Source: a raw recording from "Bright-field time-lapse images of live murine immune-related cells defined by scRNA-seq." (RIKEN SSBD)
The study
Single live mouse cells were filmed in bright field, then isolated by an automated cell picker and profiled by single-cell RNA sequencing, which gave each cell its type. One set covers three cell lines (T cell, leukemia, hematopoietic progenitor), the other primary blood CD4+ T, CD8+ T and B cells.

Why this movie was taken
It is one of many recordings linking a cell's appearance to its sequenced type, and was not chosen for any event. This cell was assigned to the leukemia line; the lines were imaged as a mixture (inferred from the file name). Greyscale transmitted light, Nikon Ti2-E inverted microscope, 20x objective, one focal plane; brightness is optical contrast and depends on focus, with no reporter. 30 frames, 1 min apart, 0 to 29 min. The field is a 32 x 32 µm crop, enlarged 4x from 100 x 100 px (0.08 µm per pixel as shown), with one fixed contrast. The crop appears re-centred on the cell each frame (inferred), so travel cannot be read. No treatment or stimulus is recorded; medium, temperature and substrate are unknown.

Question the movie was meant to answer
What do the shape, outline and internal texture of this cell look like over 29 min, and do they change?

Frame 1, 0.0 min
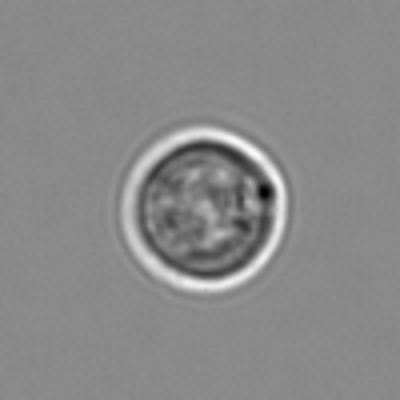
This is a single mouse leukemia-line cell, later typed by its RNA. Such blood-derived cells usually grow in suspension: a large nucleus fills much of the cell, surrounded by a thin rim of cytoplasm carrying mitochondria, vesicles and lipid droplets. Cortical actin and myosin under the membrane hold the cell round unless it polarises, blebs, crawls or divides. With no stimulus recorded, the movie probes baseline behaviour: how stable the cortex is, and how much the contents rearrange in half an hour.

The cell now looks intact and unpolarised. It is close to spherical, about 11-12 µm across, with a sharp, continuous edge and no lamellipodium, uropod, bleb or cleavage furrow, so its cortex is probably under fairly even tension and adhesion is weak. Its interior is mottled, reflecting refractive differences among chromatin, nucleoli and organelles that one unlabelled plane cannot separate; no nuclear boundary or metaphase plate can be identified. A compact body, roughly 1 µm wide, lies just inside the membrane where the outline is slightly angular. It could be a lipid droplet, a dense lysosome or granule, or a particle stuck to the surface. The slight corner there may mean that it, or local cortical slack, deforms the edge; later frames can test whether the two stay together.

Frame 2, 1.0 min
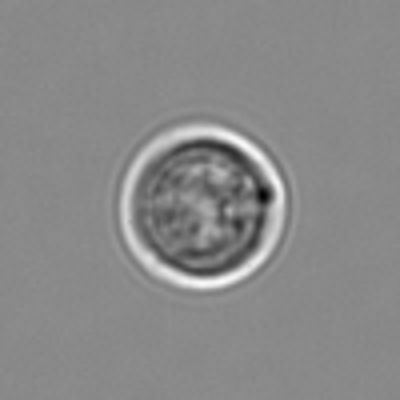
The cell stays round and about the same size, while its contents probably turn slightly clockwise as a unit, by roughly 3-4°. The dense body moves with them, about 0.4 µm along the edge, and the slightly angular corner shifts with the body. A small passive roll of a weakly attached cell, or the contents turning within the cortex, could do this. Because corner and body move together, a physical link between them gains weak support.

On the side opposite the dense body, the dark inner margin fades and a smooth, organelle-poor crescent widens by about 0.1-0.2 µm. The mottled contents have not measurably shifted across the cell, so bulk flow of clear cytosol to one side is not needed to explain it. The crescent could be the start of a broad bleb or a polarising front, but a small roll or focus change could also make it, and one minute cannot decide.

Finer texture has partly rearranged, while the larger dark patches remain recognisable, as expected if organelles jostle locally without wholesale mixing.

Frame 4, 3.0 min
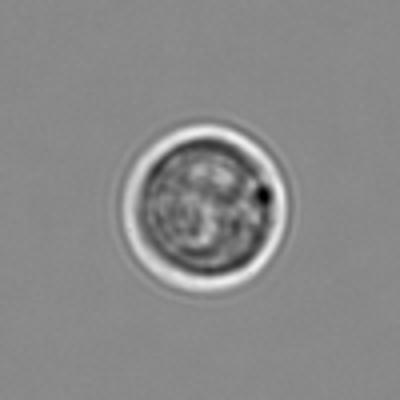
The cell has reversed the small asymmetry it showed a minute into the movie, so that shift did not lead to polarity. The organelle-poor crescent opposite the dense body narrows at 2 min and has largely closed by 3 min, with the dark inner margin again distinct near the membrane. A growing bleb or leading edge should have widened, so a brief, weak cortical imbalance that relaxed is more likely, though a small roll or focus drift remains possible.

The outline beside the dense body has also rounded off while the body, after a small step back and forth, ends where it was, just inside the edge. This weakens my earlier suggestion that the body itself makes the corner; local cortical slack that has since tightened fits better. The body's persistence means it is probably held in the cortical cytoplasm or stuck to the surface.

Inside, the contents appear to turn clockwise by about 4° between 2 and 3 min, and paler and darker patches also change shape, so a small roll accompanies local organelle movement. Cell size is essentially unchanged.

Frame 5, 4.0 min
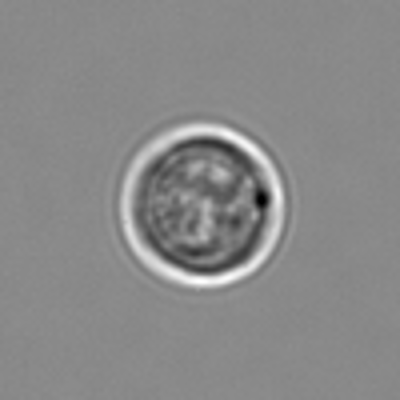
The cell stays round and unpolarised, but the dense body slides along its periphery. Relative to the pale patches deeper in the cell, it has moved roughly 0.5 µm around the edge in a minute while staying about the same distance from the membrane. Those patches do not turn with it, so simple in-plane rotation of the whole cell is unlikely. The body is therefore loosely held: it may be an organelle shifting within the cortical cytoplasm, or a particle carried on the membrane or a flowing cortex. One step cannot distinguish transport from random jostling, and a slight tilt could contribute.

The organelle-poor rim has widened a little again, both on the flank away from the dense body and just beyond the body, where the dark inner margin lies farther in. Because this recurs at more than one place, without a protrusion, weak cortical fluctuation or focus drift fits better than an emerging front. Larger internal patches remain recognisable as finer texture rearranges.

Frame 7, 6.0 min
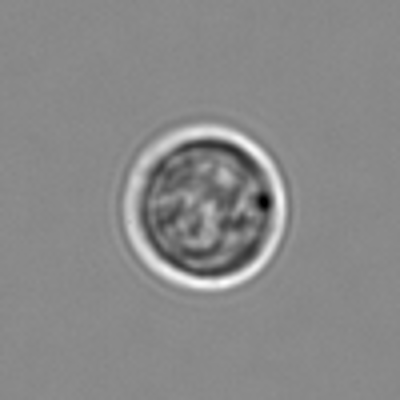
The cell remains round, unpolarised and unchanged in size, and its small rim asymmetry relaxes a second time. The organelle-poor rim on the flank away from the dense body narrows by 5 min and stays narrow at 6 min, bringing the dark inner margin back near the membrane. Having opened and closed twice without a protrusion, it probably reflects a reversible cortical fluctuation or slight tilt or focus drift, rather than a failed attempt to polarise.

The dense body moves on clockwise by about 0.3 µm to 5 min, then comes back by almost as much at 6 min. The contents turn about 3° the same way in the first of these minutes and hardly at all in the second, so part of the motion is a small turn of the cell and part belongs to the body. The reversal argues against steady cortical flow or sustained motor transport and favours a loosely confined body.

Deeper inside, one of two neighbouring pale patches fades, while dark patches on the flank opposite the body become more distinct. The central pale patch persists. Local organelle or chromatin rearrangement could explain this, but so could a small focus change.

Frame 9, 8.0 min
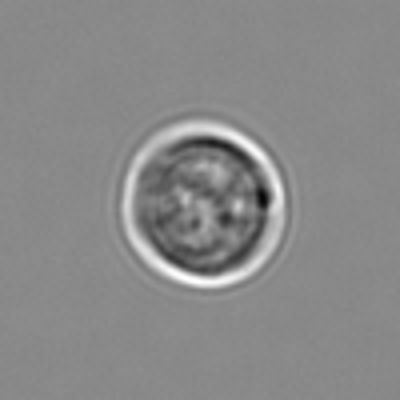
The cell now departs more clearly from a simple sphere, becoming slightly oval, with a broad, very shallow bulge on the flank away from the dense body. Its long axis exceeds its short axis by about 0.6 µm at 8 min, whereas the two differed by only 0.1-0.3 µm up to 6 min. The edge beyond the bulging sector moves out by only about 0.1 µm. Beneath it the dark inner margin is slightly kinked at 7 min and fades by 8 min, leaving a smooth, organelle-poor zone about 1 µm deep, while overall size barely changes. Local weakening of the actomyosin cortex, or of its attachment to the membrane, could let pressurised cytosol flow in as an early bleb; a small actin-driven protrusion is also possible. Tilt or part of the cell leaving focus could mimic this, so persistence matters.

Next to the dense body, the edge is angular again and a pale crescent widens along one side, while the body looks elongated along the membrane. By 7 min the body and the deeper contents had turned together by about 4° counterclockwise, so that shift was probably a small roll of the cell. The recurring corner revives the possible link between body and cortex that I had downgraded. Deeper patches remain partly recognisable, arguing against a wholesale turnover of the contents.

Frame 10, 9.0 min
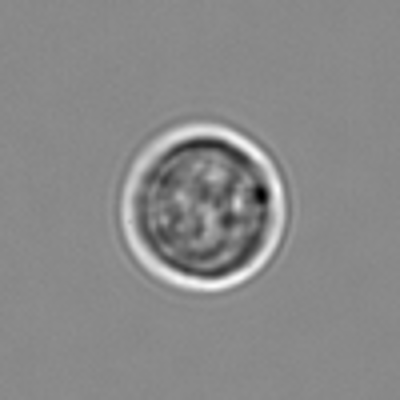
The cell turns counterclockwise by about 7° within this minute, the clearest rotation so far. The dense body moves about 0.5 µm along the edge, and the deeper contents on both sides of the cell turn by the same angle, so the body is not travelling on its own. A passive roll of a weakly attached cell, or the contents turning within the cortex, would carry everything together like this.

At the same time the cell loses most of its oval shape and of the shallow bulge away from the dense body, so neither became a lasting front. The dark inner margin is visible there again, though fainter than elsewhere. In other cells, blebs retract over about 1-2 min as the cortex reforms and contracts (PMC4632591), so this timing would suit a small bleb. However, the edge draws back by only 0.1-0.2 µm, so tilt or a focus change fits just as well.

Near the dense body, the pale crescent narrows too, although the neighbouring edge stays slightly angular. The body looks more compact, the dark and pale patches beside it persist, and finer texture toward the former bulge sharpens and rearranges.

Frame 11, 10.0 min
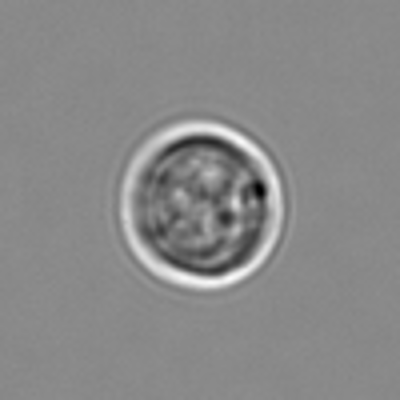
The cell stays round and the same size, while the clearest change is among the contents near the dense body. A short dark streak now lies just inward of the body, separated from it by a narrow paler gap, and the dark patch deeper in has become rounder and sharper without moving appreciably. Small organelles in the cytoplasm may have shifted or turned there, but objects coming into focus would look much the same. The body itself is stretched along the membrane again and moves only about 0.2 µm, within the uncertainty, so it still looks confined.

On the opposite flank, the dark inner margin fades again without the membrane advancing. That repeat further weakens the bleb idea, favouring tilt, focus or a shift of the contents. The outline stays slightly flattened beside the body and more angular along the neighbouring flank, so cortical tension may be mildly uneven, but no front or furrow forms.

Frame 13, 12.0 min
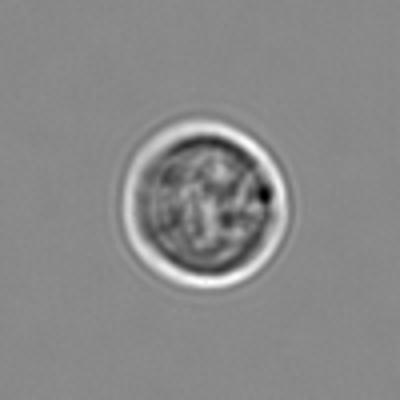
The cell probably turns slightly as a unit, by roughly 5-10° clockwise, while staying round and the same size. Between 10 and 11 min the dense body moves about 0.5 µm along the edge, then nearly stops. This time a deeper pale patch and the dark patch inward of the body shift in the same rotational sense, as do dark patches on the opposite flank by 12 min. A small passive roll of a weakly attached cell, or the contents turning within the cortex, could do this. The body therefore need not be transported independently, unlike at 4 min, when deeper patches did not follow it.

The dark streak beside the body blends into its surroundings, and a pale elongated zone becomes clearer near the centre, so some tilt or local organelle movement accompanies the turn. The outline just beyond the body is angular again. Opposite, the dark inner margin sharpens at 11 min and fades by 12 min without a protrusion, which still favours tilt or focus over blebbing.

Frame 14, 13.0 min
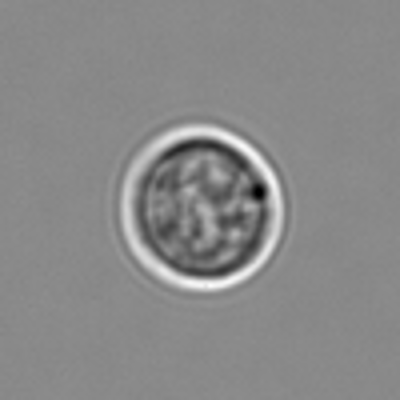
The dense body moves back counterclockwise by about 0.5 µm along the edge, while the deeper contents turn the same way by only about 2°. The earlier clockwise turn carried body and contents together; this step mostly does not, so the body has again slid past the structures inside it. It may be loosely confined in the cortical cytoplasm, or be carried by the membrane or cortex. Its reversal argues against persistent cortical flow or steady rotation and suits jostling within a limited stretch of the periphery, with some tilt possible.

On the flank opposite the body, the dark inner margin returns and is now nearly continuous around the cell, while the body looks rounder and more compact. The dark patch inward of the body stretches toward the edge and becomes fainter. These changes fit a small roll or focus shift without any protrusion or change in cell size. The cell stays slightly oval but shows no sign of polarising.

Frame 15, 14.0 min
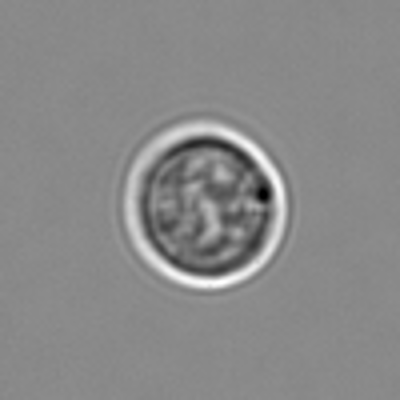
The cell stays round, unpolarised and about the same size, but its cortex becomes less even near the dense body. The flank just beyond the body flattens and meets a sharper corner right beside it. The corner has now faded and returned more than once while the body stayed near it, so a local link between body and cortex remains possible; a region of uneven cortical tension that happens to lie beside it would look the same.

The body moves clockwise along the edge by about 0.35 µm, and the deeper contents turn the same way by only 2-3°, more on the far flank than beside the body. A slight turn of the cell may contribute, but part of the step again looks like small, confined movement at the periphery.

On the flank anticlockwise of the flattened one, the organelle-poor rim broadens slightly, but tilt could produce this. The central pale zone becomes a clearer curved band, while its neighbours persist, suggesting modest local rearrangement or refocusing rather than mixing.

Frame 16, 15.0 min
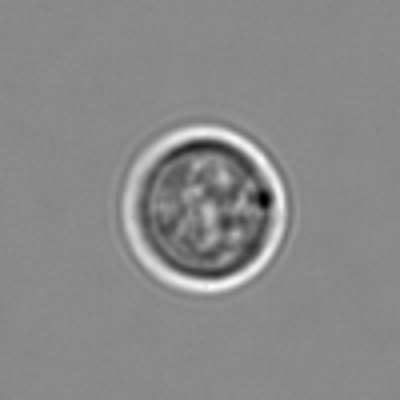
The cell's cortex evens out again beside the dense body. The neighbouring flank, flattened a minute ago, is now more gently curved and its corner is softer, with overall size essentially unchanged. The body holds its place relative to the cell edge while the corner relaxes, as it did near 3 min. Its presence alone therefore does not set the shape; fluctuating local cortical tension or a slight tilt fits better, though a weak link between body and cortex is not excluded.

Inside, small structures appear to rearrange without the contents turning together. The curved pale band near the centre becomes uneven, with a narrower waist between two brighter parts, and a diffuse dark area inward of the body resolves into two compact spots. The larger pale patches near them keep their positions. Organelles or chromatin shifting by less than a micron could do this, as could a small focus change. The rocking does not resume, and no front, bleb or furrow forms.

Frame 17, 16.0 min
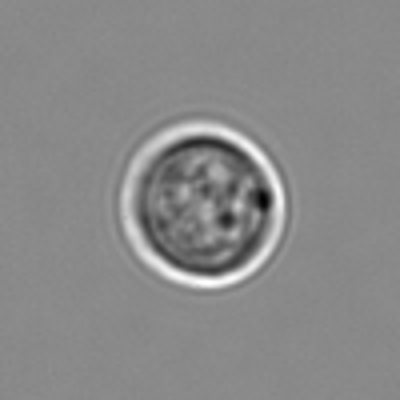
The cell's contents rearrange more than in most minutes, and the dense body slides about 0.4 µm clockwise along the edge while lengthening along the membrane. The deeper contents do not turn with it, so the body again moves past them, as at 4 and 13 min. Of the two small spots inward of the body, the outer one nearly disappears and the inner one becomes rounder and darker, about 1 µm wide. It lies within a few tenths of a micron of where a dark patch has been since about 7 min. It is therefore probably a lasting organelle, granule or dense chromatin region that has come into better focus; nothing here shows fusion of the pair.

A second, smaller spot also sharpens inward and anticlockwise of the body, while the curved pale band breaks up and dims. Such widespread change favours a slight roll out of the plane or focus shift, perhaps with local movement.

The outline becomes mildly angular and more oval again, flatter beside the body and on part of the far flank. Uneven cortical tension or tilt could explain this. Cell size is essentially unchanged, and no bleb, front or furrow appears.

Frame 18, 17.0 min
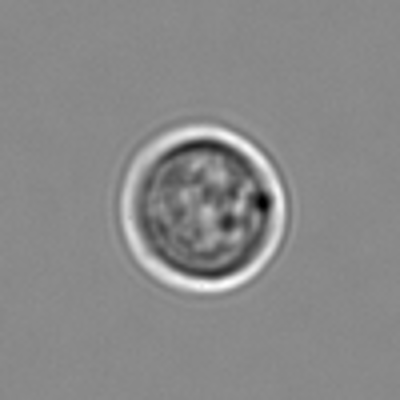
The cell largely holds its arrangement this minute, which suggests that some of its internal structures last longer than the fine texture around them. The round dark spot inward of the dense body persists at nearly the same size and spacing from it, and the smaller dark spot and larger pale patches nearby also remain. This adds to the evidence that the round spot is a real organelle, granule or dense chromatin region rather than a passing focus effect. Finer texture nearer the centre blurs and changes, as local jostling or a slight focus shift would produce.

The dense body stays in place within measurement error. The edge beside it is about as angular as a minute ago, and the flatter stretch on the far flank relaxes partly but keeps a faint kink. Mildly uneven cortical tension or tilt could explain this; cell size is unchanged and no bleb, front or furrow appears.

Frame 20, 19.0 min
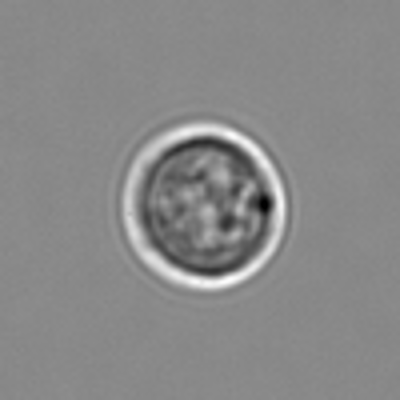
The cell stays round, unpolarised and the same size, and its contents turn slightly clockwise, by about 4° in two minutes. The dense body moves about 0.35 µm along the periphery through the same angle, mostly by 18 min. The round dark spot inward of it and the pale patches nearby turn with it, and by 18 min structures on the opposite flank do too. Body and contents therefore move together this time, as a small passive roll would make them.

The round spot survives both minutes, supporting a real organelle, granule or dense chromatin region, although it becomes paler and less crisp. Fine texture on the far flank also softens as the dark inner margin there becomes more continuous, so a slight tilt or focus change probably contributes.

The flank beside the body stays slightly flattened and the faint kink on the far flank persists, so the cell remains mildly oval, probably because cortical tension is a little uneven. No bleb, front or furrow forms.

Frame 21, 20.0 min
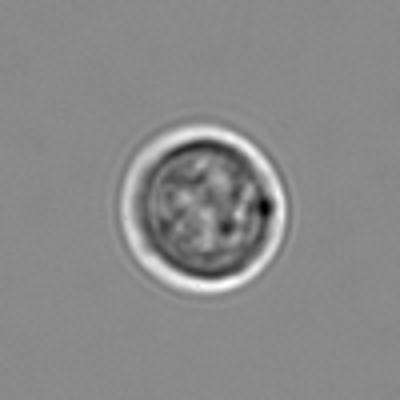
The cell mostly holds both its internal arrangement and its mildly oval outline this minute. The flank just anticlockwise of the dense body stays slightly flattened, and the kink on the far flank persists. These departures from a circle now keep the same places from minute to minute, which suggests lasting unevenness in the cortex or a steady tilt rather than rapid fluctuation; the movie cannot tell which. The body keeps its place relative to the cell edge.

The round spot inward of the body becomes darker and more compact, with almost no movement relative to its neighbours. Its paling by 19 min was therefore probably a small focus or tilt change, not loss of the structure. Larger pale patches also persist, and the slight clockwise turn does not continue. Cell size is unchanged, with no bleb, front or furrow.

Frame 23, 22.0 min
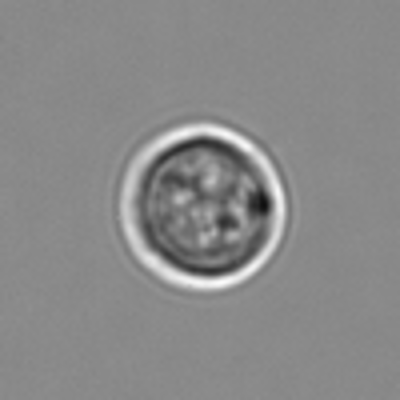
The cell becomes more oval at 21 min and partly relaxes by 22 min, while its contents change abruptly. At 21 min the flank beside the dense body and the opposite side of the cell flatten together, so the long axis exceeds the short one by about 0.8 µm; a minute later the difference has halved. A blunt angle remains about a quarter-turn anticlockwise of the body, and the far-flank kink sharpens, then softens without disappearing. A brief rise and fall of uneven cortical tension could do this, as could tilt; no bleb, front or furrow forms, and cell size is unchanged.

Between 21 and 22 min the cell probably also tilts slightly or shifts in focus. The dense body broadens toward the cell interior, gaining a darker but still fainter inner part and reaching about 1.6 µm across. In the same minute the round spot inward of it becomes wider and lobed, and the dark inner margin on the opposite flank grows more continuous. Such widespread change argues against growth or fusion of one organelle, though a second small granule lying against the body could explain its fainter part. The larger pale patches remain recognisable, so the contents have not mixed.

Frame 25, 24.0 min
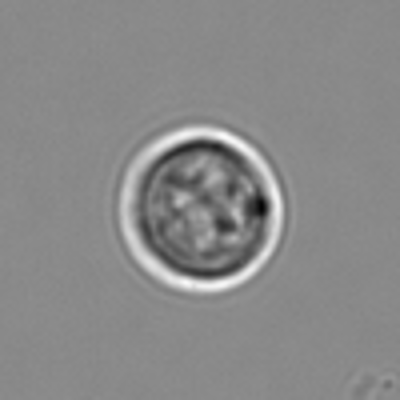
The cell stays unpolarised and the same size, and its contents turn about 2° one way by 23 min and then about 4° clockwise by 24 min. The dense body does not follow either turn, holding its place at the edge, so the contents can rotate slightly past it. This fits a body held at the membrane or cortex while the interior shifts within, although a small tilt could contribute. Its fainter inner part persists through 23 and 24 min. A lasting structure, such as a second granule or organelle lying against it, is therefore more likely than I suggested at 22 min, although a sustained tilt could still explain it.

The small dark spot 2-3 µm inward and anticlockwise of the body, which had dimmed at 22 min, sharpens again by 23 min and remains at 24 min. It lies within about half a micron of the small spot seen there since 16 min, so it is probably the same granule or chromatin region back in focus. The lobed spot pales at 23 min and darkens again by 24 min without shifting appreciably. The pale patches near the centre blur together over the same minute.

The blunt angle in the outline softens, but the cell stays mildly oval and its kinked flank changes little.

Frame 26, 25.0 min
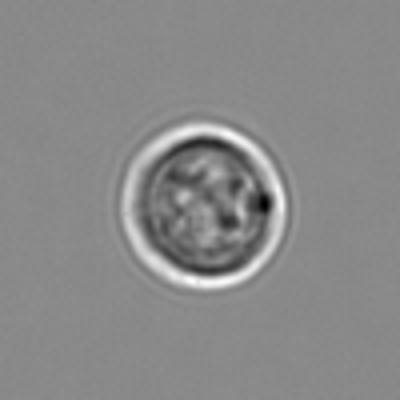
The cell holds its internal layout almost unchanged this minute, so its larger inclusions and even much of its fine texture are more stable than earlier in the movie. The dense body, the lobed spot inward of it and the smaller spot all keep their places relative to the cell edge and to one another, within measurement error.

The smaller spot becomes slightly darker, which favours a real granule or chromatin region near focus over a passing fluctuation. The fainter part beside the dense body also persists, with a clearer pale band separating it from both spots. This strengthens the case for a second granule or organelle there, though still not against a sustained tilt.

The outline keeps its mildly oval form, with the flank anticlockwise of the body no flatter than before. Lasting, mildly uneven cortical tension or tilt still fits; the cell remains unpolarised and the same size, with no bleb or furrow.

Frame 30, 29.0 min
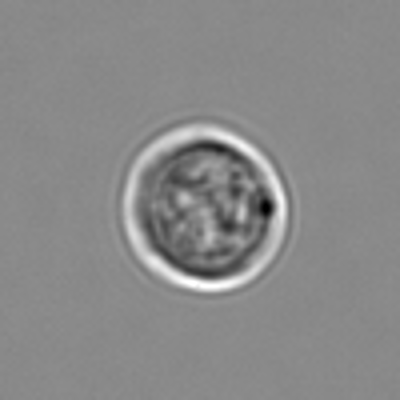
The cell ends the movie unpolarised and the same size, with unusually quiet contents but a more oval outline. Between 25 and 29 min the interior changes less from minute to minute than at any earlier stage, so large and small structures mostly hold their places. By 28-29 min, the flank anticlockwise of the dense body and the far flank flatten together and the far-flank kink is sharper, so the long axis again exceeds the short one by about 0.7-0.8 µm. The organelle-poor rim also widens on part of the flank away from the body and just clockwise of it, without a protrusion. Uneven cortical tension or a slight tilt still fits.

The dense body holds its place to within about 0.3 µm but loses part of its fainter inner portion between 27 and 28 min. That weakens my case for a second granule against it; such a granule may have moved, but tilt or focus is as likely. The smaller spot elongates by 27 min, then resolves into two, perhaps neighbouring granules separating or overlapping differently in focus. The lobed spot and adjacent pale band persist.

Over 29 min, therefore, the cell keeps its size and never forms a sustained bleb, migration front or division furrow, but its outline goes from nearly circular to mildly oval along a fixed axis.

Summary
A rounded, blood-derived cell keeps its form because cortical actomyosin balances internal pressure, while organelles and chromatin jostle inside. This leukemia-line cell stays intact and about 11-12 µm across from 0 to 29 min, its outlined area varying by about 3% in all, so that balance probably holds, though neither tension nor cortex was measured. Its departures from a sphere are small but not all reversible. Nearly circular up to 6 min, it is then mildly oval, with the flank beside the dense body and the opposite side flattened. The shape is strongest at 8, 14, 21 and 28-29 min, relaxing partly after the first three. An organelle-poor crescent widens away from the dense body at 1, 4, 8 and 29 min; the earlier three shrink again, and the membrane moves by no more than 0.1-0.2 µm. Uneven cortical tension, or slight tilt and focus drift, could produce both.

The contents turn by a few degrees back and forth, most clearly counterclockwise at 9 min and clockwise at 11 min, so the cell or its interior wobbles without steady rotation. The dense body stays at the periphery. It sometimes turns with the contents (9, 11 and 18 min) and sometimes slides past them (4, 13 and 16 min). Fine texture rearranges within minutes at first and less later, whereas a dark spot inward of the body keeps its place from about 7 min to the end, fainter at 13-14 min and lobed after 22 min. The cell forms no lasting front, furrow or sustained bleb.

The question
The movie answers the question clearly for overall shape, but only partly for outline and texture. The cell stays unpolarised with nearly constant size (compare 0, 14 and 29 min). Its edge remains continuous but goes from nearly circular (5 min) to mildly oval (14, 21 and 29 min). Its contents remain mottled and centred to within about 0.1-0.2 µm from minute to minute, and the dense body persists throughout. One unlabelled focal plane cannot separate true rearrangement from tilt or refocusing, or identify organelles. Frames a minute apart would also miss most of any cortical pulsing, which in other cells cycles in 60-200 s (PMC8982894). Travel cannot be read. Three other leukemia-line cells from the same project deform much more, with protrusions or an elongated body, so this cell's quiet roundness should not be taken as typical of the line.

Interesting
First, the cell's ovality is lasting. Its long axis exceeds the short by about 0.15 µm on average up to 6 min and by about 0.5 µm afterwards, reaching 0.8 µm at 21 and 28 min, with almost the same axis after 11 min. The cortex may have become lastingly uneven, or the cell may have settled at a tilt. I am fairly sure of the shape change, not its cause. Fast z-stacks with a membrane label, with and without myosin inhibition, could test it.

Second, the contents become quieter. After allowing for small turns, the minute-to-minute change falls from roughly 40% of the internal contrast in the first 10 min to about 20% in the last 5, although contrast itself does not fall. Less organelle movement or less rolling would both fit. Organelle dyes with faster imaging, and more cells, would help.

Third, the dense body ends about 1.3 µm clockwise of its start, but not by steady travel: it was nearly that far by 5 min, back at its start by 10 and 13 min, and settled from 16 min. The contents did not turn as far, so slow roll of the whole cell is unlikely to explain the shift alone. It may be a granule confined in the cortex or a surface particle. I am fairly sure of the motion, not its identity; lipid and lysosome dyes, a membrane label and 3D tracking would help.

